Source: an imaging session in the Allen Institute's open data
# A resting visual cortex keeps answering after the event is over

When this mouse sat still and watched a regular train of drifting gratings, its layer 2/3 was most active with nothing on the screen. The neurons fell almost silent just after each grating vanished, then rebounded in a burst 0.31 s after it had gone. The burst favoured the cells that preferred the grating just seen, and it disappeared when the mouse ran.

Deeper neurons kept a much longer record of something else. A shuffle on the running disc lasting about a second raised their activity for some 20 seconds. The experiment was built to study how cortex reacts to a broken visual sequence, and ordinary tuning explained most, though not all, of the response to those breaks.

## The circuit and the experiment

Primary visual cortex (V1) receives signals from the eye through the thalamus, mainly in layer 4. Layer 2/3 passes them on to other cortical areas, including the neighbouring lateromedial area (LM), and layer 5 also projects out of the cortex. Many of these neurons prefer stripes of one orientation or direction. Their activity also depends on what the animal is doing.

The mouse, a 109-day-old male, was head-fixed on a running disc with no task or reward. Its excitatory and inhibitory neurons both carried a fast calcium indicator, jGCaMP8s, concentrated in the cell body. V1 and LM were each imaged at four depths, about 11 times a second for 74 minutes, yielding 1,475 cells. Of these, 136 lay near 60 µm, around the lower edge of layer 1, and 588 lay near 200 µm, in layer 2/3. The 751 "deeper cells" lay near 300 and 400 µm, probably from the base of layer 3 to the top of layer 5. Layers are inferred from depth alone.

Four kinds of stimulation matter here:

- **Paced gratings:** 14 directions in random order, each shown for 0.37 s and followed by 0.33 s of grey, with occasional omissions. These came before and after the sequence.
- **The sequence:** gratings at 90°, 45°, 0° and 45°, then grey, each lasting 0.27 s. It ran 1,248 times. The third item was replaced by 90°, 45°, grey or a stripeless screen, 35 times each.
- **A random stream:** the 14 directions back to back, at the speed of the sequence, later in the session.
- **A single repeated grating:** 0°, at irregular intervals.

The mouse ran for only 12% of the session, but much of that fell during the paced gratings. This gave 444 still and 429 running presentations to compare. Below, "activity" means firing estimated from calcium signals, and ranges in brackets are 95% confidence intervals. Bands and bars in the figures show standard errors.

## Layer 2/3 pauses, then bursts, when a grating ends

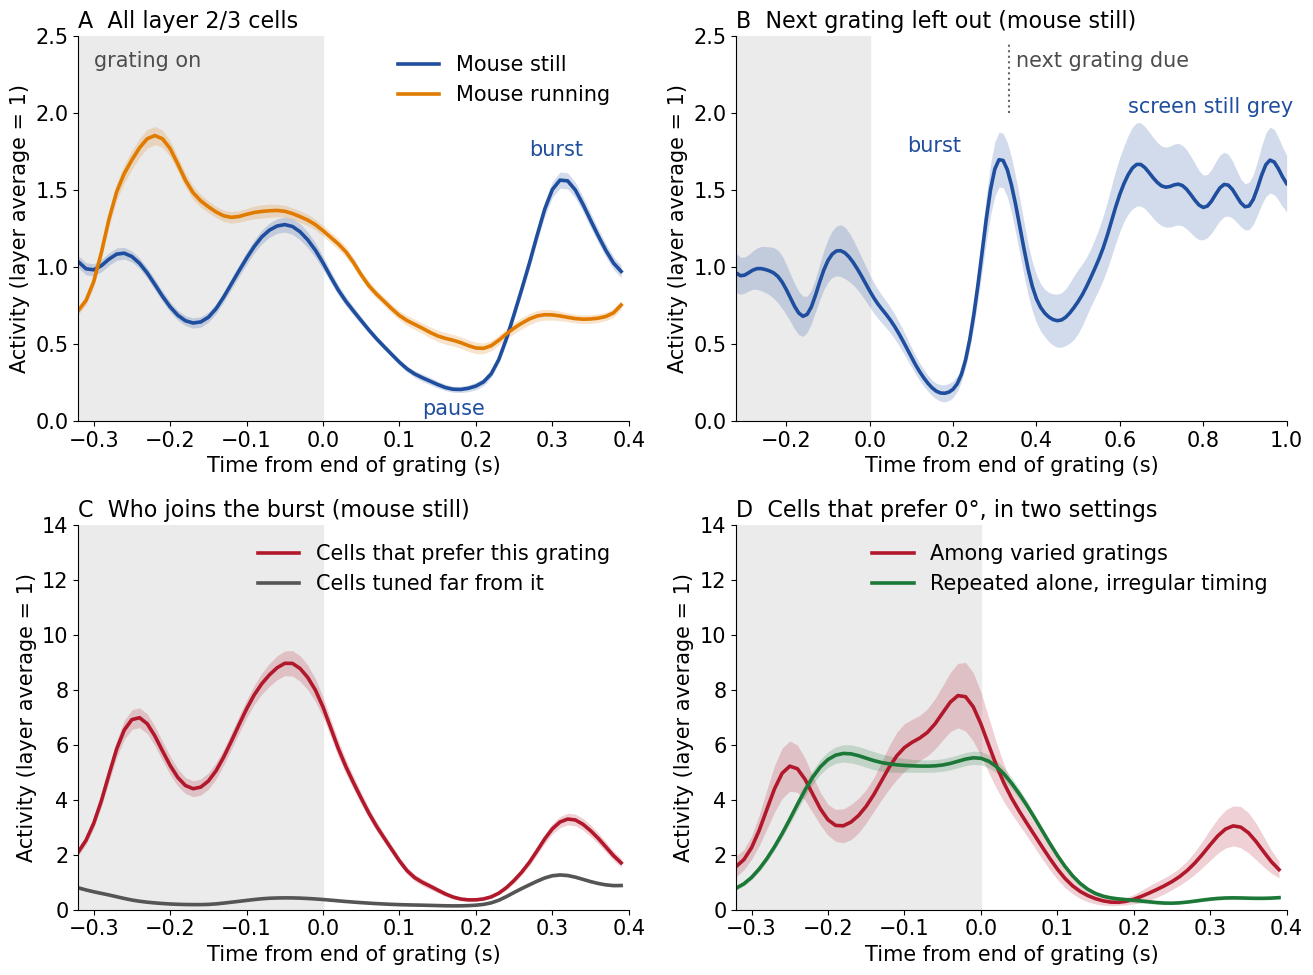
In the still mouse, layer 2/3 activity dropped to a fifth of its session average about 0.2 s after each paced grating ended (panel A). It then rose 7.3-fold (6.1–9.0) in little more than a tenth of a second. The burst was 1.5 times the layer's mean activity during the grating itself. It peaked at the same moment in V1 and LM, and its size varied together in the two areas from trial to trial (correlation 0.54).

Two thirds of layer 2/3 cells took part over the session, although only about 7% were detectably active in any one burst. Deeper cells showed a weaker version, rising 2.6-fold near 300 µm and 2.1-fold near 400 µm.

Running all but abolished the burst. Layer 2/3 activity rose only 1.4-fold over the same interval, and just 5% of cells showed a reliable rise. The same layer responded 56% more strongly to preferred gratings during running, so running moved its activity into the time when the stimulus was present.

The burst was not a response to the next grating, since it was undiminished on the 34 still trials when that grating was left out (panel B). On those trials activity dipped again, then settled at nearly the burst's height. The burst was only 1.1 times (0.85–1.4) this later grey-screen level, so the sevenfold rise mostly reflects the depth of the pause.

The burst was about 30% smaller after the sequence than half an hour earlier, and it occurred with both small and large pupils. It was also plain in uncorrected fluorescence, where it was larger in cell bodies than in the surrounding tissue.

A likely mechanism is rebound from inhibition. When visual drive stops, inhibition may outlast excitation, and cells then recover together. Mouse visual cortex is known to produce 3–5 Hz rhythms, which have been tied to its loop with the thalamus (Nestvogel and McCormick, 2022). A thalamic origin is disputed for some such rhythms (see White and colleagues, 2026). The two dips here were about 0.3 s apart, and my guess is that the grating sets this resting rhythm ringing. No thalamic cells were recorded.

## The burst carries a faint copy of the last grating

During the burst, layer 2/3 cells that preferred the vanished grating were 2.7 times (2.3–3.1) as active as cells tuned far from it (panel C). Preferences were measured on separate trials. The preferring cells reached 49% of their activity during the grating, compared with 12% at the same moment in the running mouse.

The copy was poor. A single snapshot of all cells identified the direction on 94% of trials during the grating and on 24% during the burst, where chance is 7%. Cells that fired five times more for one direction than for its opposite kept only a 1.4-fold preference in the burst.

The burst probably amplifies a trace that is there anyway. Direction could still be read on 17% of trials during the pause. In the running mouse, the little activity that remained was about as biased toward the last grating (2.4-fold). Recently driven cells may stay slightly more excitable, so that a general rebound recruits them first. Funayama and colleagues (2015) found a related, longer-lasting reactivation in mouse V1 after brief flashes, and it too was selective for orientation.

The copy did not follow every grating. Cells preferring 0° rebounded to about half of their response when that grating appeared among the paced ones. They reached only 9% when it was repeated alone at irregular intervals (panel D). Leftover calcium is therefore an unlikely explanation, since the cells responded strongly in both settings. The whole layer's rebound was also weaker with the repeated grating, at 2.3-fold.

Repetition may tire the cells that would otherwise rebound. Over the first dozen repeats they still reached about 40%, which hints that regular timing is not needed. The grey gaps in the sequence and the random stream held no copy, but they followed shorter gratings and ended before a burst would peak.

## A fidget excites deeper cells while layer 2/3 briefly dips

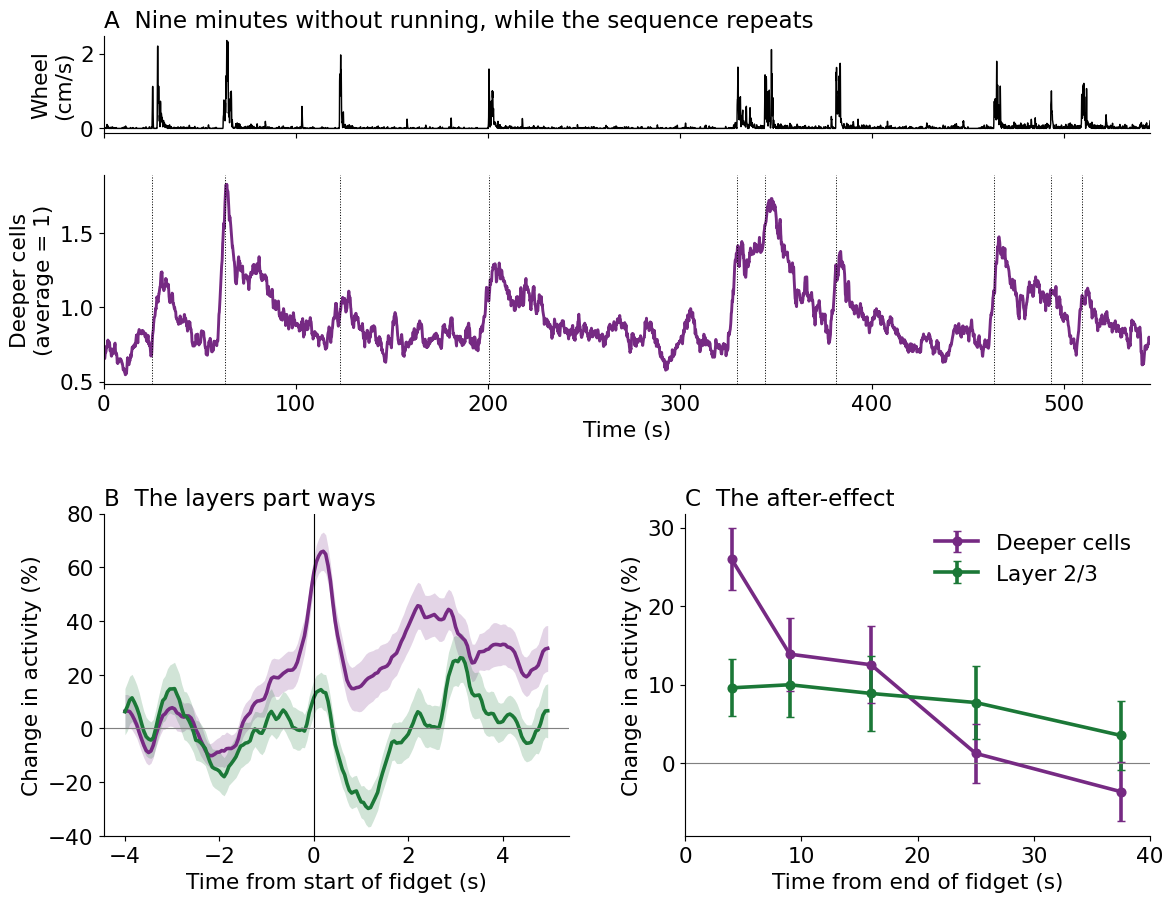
During its long rests the mouse occasionally shifted on the disc without going anywhere. Forty-four such fidgets followed at least 20 s of stillness. A typical one lasted 1.3 s and rocked the disc through about a centimetre.

In the first two seconds, deeper cells became 32% more active (20–44%). Layer 2/3 flickered up, then dipped by about 20% between 0.5 and 1.5 s, leaving no clear net change (panel B). Deeper cells sagged at the same moment but stayed above their resting level. In layer 2/3, about a third of cells were reliably suppressed and only 6% excited. Among deeper cells, about 30% were excited and 13% suppressed. The deepest V1 cells rose most, by 64%. Sustained running was different, since in V1 it raised activity at both levels.

Movement can shift cells out of focus, and some of the dimming may have that cause. However, large calcium transients became 22% rarer in layer 2/3 and 28% more common below, which points to real changes in firing. Layer 2/3 also dipped during fidgets in which the eyelids did not narrow.

The deeper cells began before the disc moved. Across 41 movements that started from a quiet disc, their activity was already up 18% (6–30%) between 1 and 0.5 s beforehand. Layer 2/3 showed no reliable change then. The warning was weak: the population ranked a coming movement above an ordinary still moment 65% of the time, against 50% by chance and 99% once movement had begun. More than a second ahead it gave no warning. Whisker or posture changes may precede the disc, so this need not be a plan to move.

Input from arousal systems is a plausible cause. Brief body twitches in mice accompany whisking, which marks the release of acetylcholine and noradrenaline in cortex (Zimmer-Harwood and colleagues, 2026). In visual cortex, stimulating acetylcholine fibres strengthens responses in layer 5 but not in layer 2/3 (Yogesh and Keller, 2024), though many deeper cells here probably lay in layer 4. The superficial dip would need something further, perhaps local inhibition.

## Deeper cells stay raised long after the fidget

Through minutes of rest, the deeper population traced a sawtooth, jumping at each fidget and sliding slowly down (panel A above). Its activity was 26% above the earlier level 2–6 s after the disc stopped, 12% above at 12–20 s, and back to that level by 20–30 s (panel C). The decay had a time constant of about 13 s (8–21 s). Randomly chosen still moments showed no such rise. In the first ten seconds, 31% of deeper cells were reliably raised and 2% lowered. Layer 2/3 recovered from its dip to a smaller rise of about 10%, which lasted about as long.

The extra firing was mostly background. During the sequence, deeper cells were 23% more active shortly after a fidget than after a long rest, but their stimulus-locked swings grew by only 6%. The deepest cells were an exception, with larger swings.

Unexpectedly, the pupil did not stay dilated. It was no wider 6–12 s after a fidget than before, and the largest after-effects tended to come with a shrinking pupil (correlation −0.46). An observer using running and pupil size as guides to arousal would have missed the change. The eye did drift during rest and jump back with fidgets, and bigger jumps tended to go with bigger after-effects (23% against 9%). A changed view of the screen may therefore contribute, and the drift also makes pupil size less certain.

My guess is that each fidget interrupts a slide toward drowsiness, and that a slowly fading neuromodulator holds the deeper cells closer to threshold. This state seems separate from the one that controls the layer 2/3 burst. The burst was already at full size within 3 s of the end of a movement and stayed so through long rests.

## A grating suppresses nearly as many cells as it excites

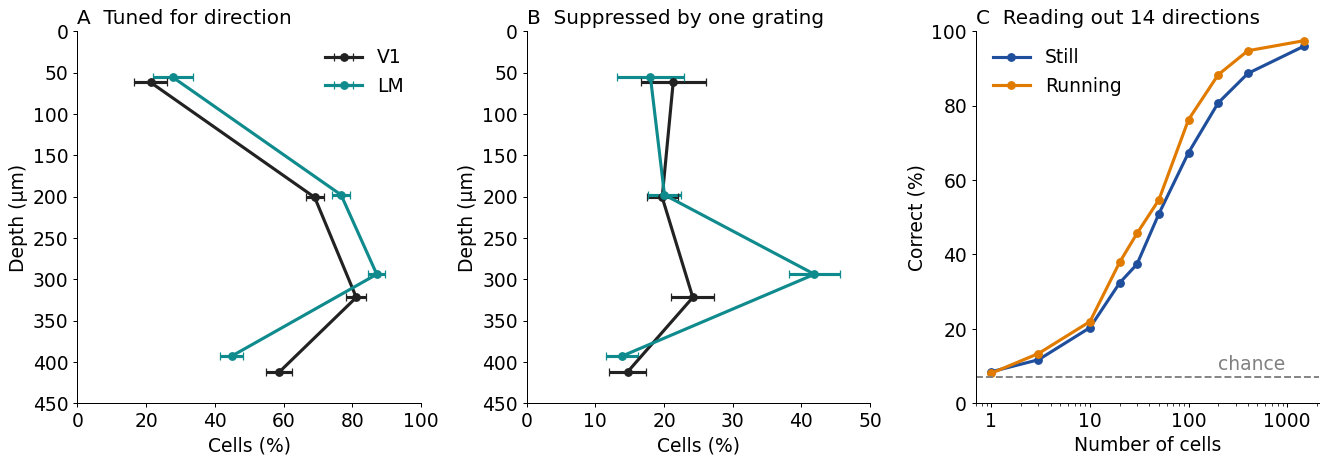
Overall, 65% of cells responded differently to different directions. The share rose from 24% near 60 µm to 73% in layer 2/3 and 84% near 300 µm, then fell to 51% near 400 µm (panel A). O'Herron and colleagues (2020) likewise found that responsiveness increases toward layer 4. The shallowest and deepest cells gave weaker signals here, so their shares are probably underestimates.

When the single repeated grating appeared after about a second or more of grey, it excited 26% of cells and suppressed 22%. The clearly suppressed cells fell to 18% of their grey-screen activity, measured on trials not used to pick them. Total activity changed by only 2%, but this hid opposite shifts: a fall of about 30% near 300 µm in LM and a rise of 16% (2–34%) across the other fields.

Suppression was most common in that LM field, where it affected 42% of cells (panel B). Cells near 300 µm in both areas were active about three times as often as those in layer 2/3, so they had more firing to lose. Cells tuned away from the grating were suppressed twice as often as those tuned near it (27% against 13%). This fits broadly tuned inhibition that only well-matched cells overcome.

## About fifty cells name the direction half the time

In the still mouse, 10 randomly chosen cells identified which of the 14 directions had been shown on 20% of held-out trials. Fifty cells reached 51%, 100 reached 67%, 400 reached 89%, and the whole population reached 96% (panel C above). Fifty layer 2/3 cells did better in LM than in V1 (63% against 45%), although each area contributed only one field at that depth.

Running raised the score for 100 cells to 76%, and running also helped within each of the two paced blocks. The pattern for each direction was largely preserved: a whole-population readout learned during running scored 89% on still trials. Running therefore seems mainly to strengthen an existing code, which matters most to a downstream neuron that samples few cells.

Behaviour itself was easy to read. Thirty random cells told running from rest with 84% accuracy and 100 cells with 92%, against 52% when the running record was shifted in time.

## Cells mostly report the item shown when the sequence breaks

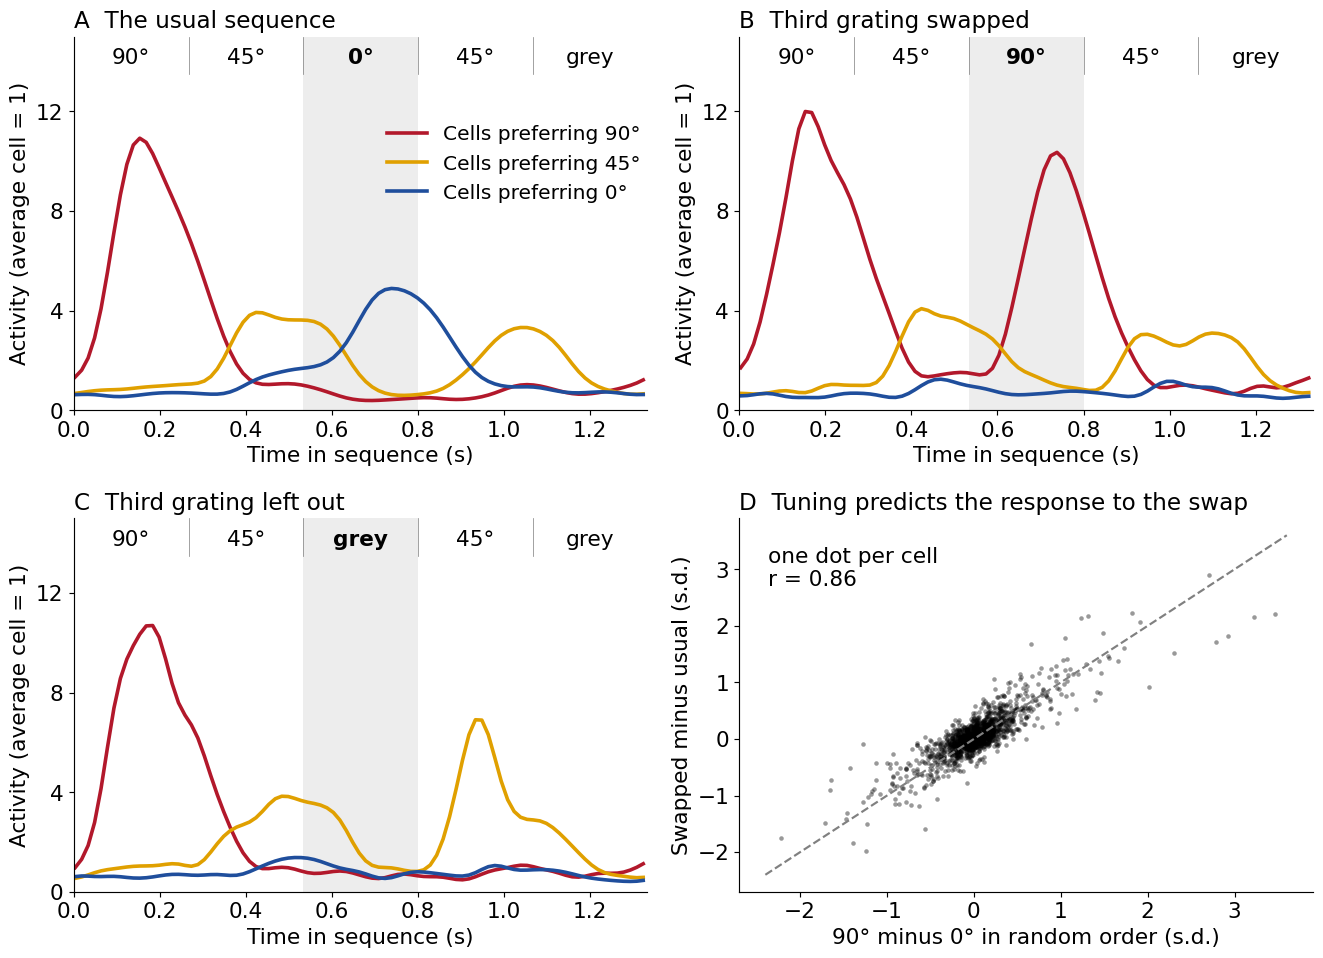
During the sequence, cells preferring 90°, 45° and 0° fired in turn (panel A). Replacing the expected 0° with 90° raised activity in about a fifth of cells and lowered it in about a tenth. This could pass for surprise, but the same two gratings in the random stream predicted each cell's change closely (correlation 0.86, panel D). Total activity rose 32% with the swap, and 90° outdid 0° by 27% in the random stream too. The 90° cells responded slightly less to their unexpected grating than to its expected appearance at the start (panel B).

The totals hid a difference between areas. Layer 2/3 of V1 rose 60% (29–97%) with the swap, although the two gratings drove it equally in the random stream. In LM the same layer rose less than predicted (14% against 45%). The V1 excess could be an error signal or adaptation to the much-repeated 0°.

When grey replaced the third grating, the 0° cells did not fill it in. Their activity fell to 15% of normal (panel C). The whole population responded to this unexpected grey at 0.93 times (0.72–1.14) its response to the routine grey that ended each cycle. Only about 1% of cells reliably responded more. The stripeless screen excited a few cells, but it probably changed brightness and had no matching control.

Ordinary adaptation could account for much of what repetition did. Cells preferring 45°, which were driven twice per cycle, gave only 59% and 44% of their random-stream response. Cells driven once per cycle gave 83–93%. Knudstrup and colleagues (2024, a preprint) found no error signal for substituted gratings in V1 layer 2/3. After days of training, they did find extra activity when a grating stayed on in place of the next.

The closest match here was the 45° replacement, which showed the same grating three times running. Layer 2/3 responded no more to it than to the cycle's first 45°. Yet it responded 43% more strongly to the next cycle's first 45°, over a second later. The increase appeared in both halves of the 35 trials and included cells tuned to other orientations. The pupil and disc showed no reaction. Adaptation alone predicts a decrease. The effect could be a delayed signal of the break, or a disturbance of the rhythm that produces the burst. It emerged from many comparisons and needs repeating.

## What this session suggests

In this one mouse, activity depended on the recent past over two very different spans: a third of a second for the last grating in layer 2/3, and tens of seconds for the last movement, most strongly in deeper cells. The mechanisms offered for both are hypotheses. The burst also bears on how expectation is studied. It arrived just when the next grating was due and survived that grating's omission, so it looks like a prediction. Yet the pattern it carried was that of the grating already gone.

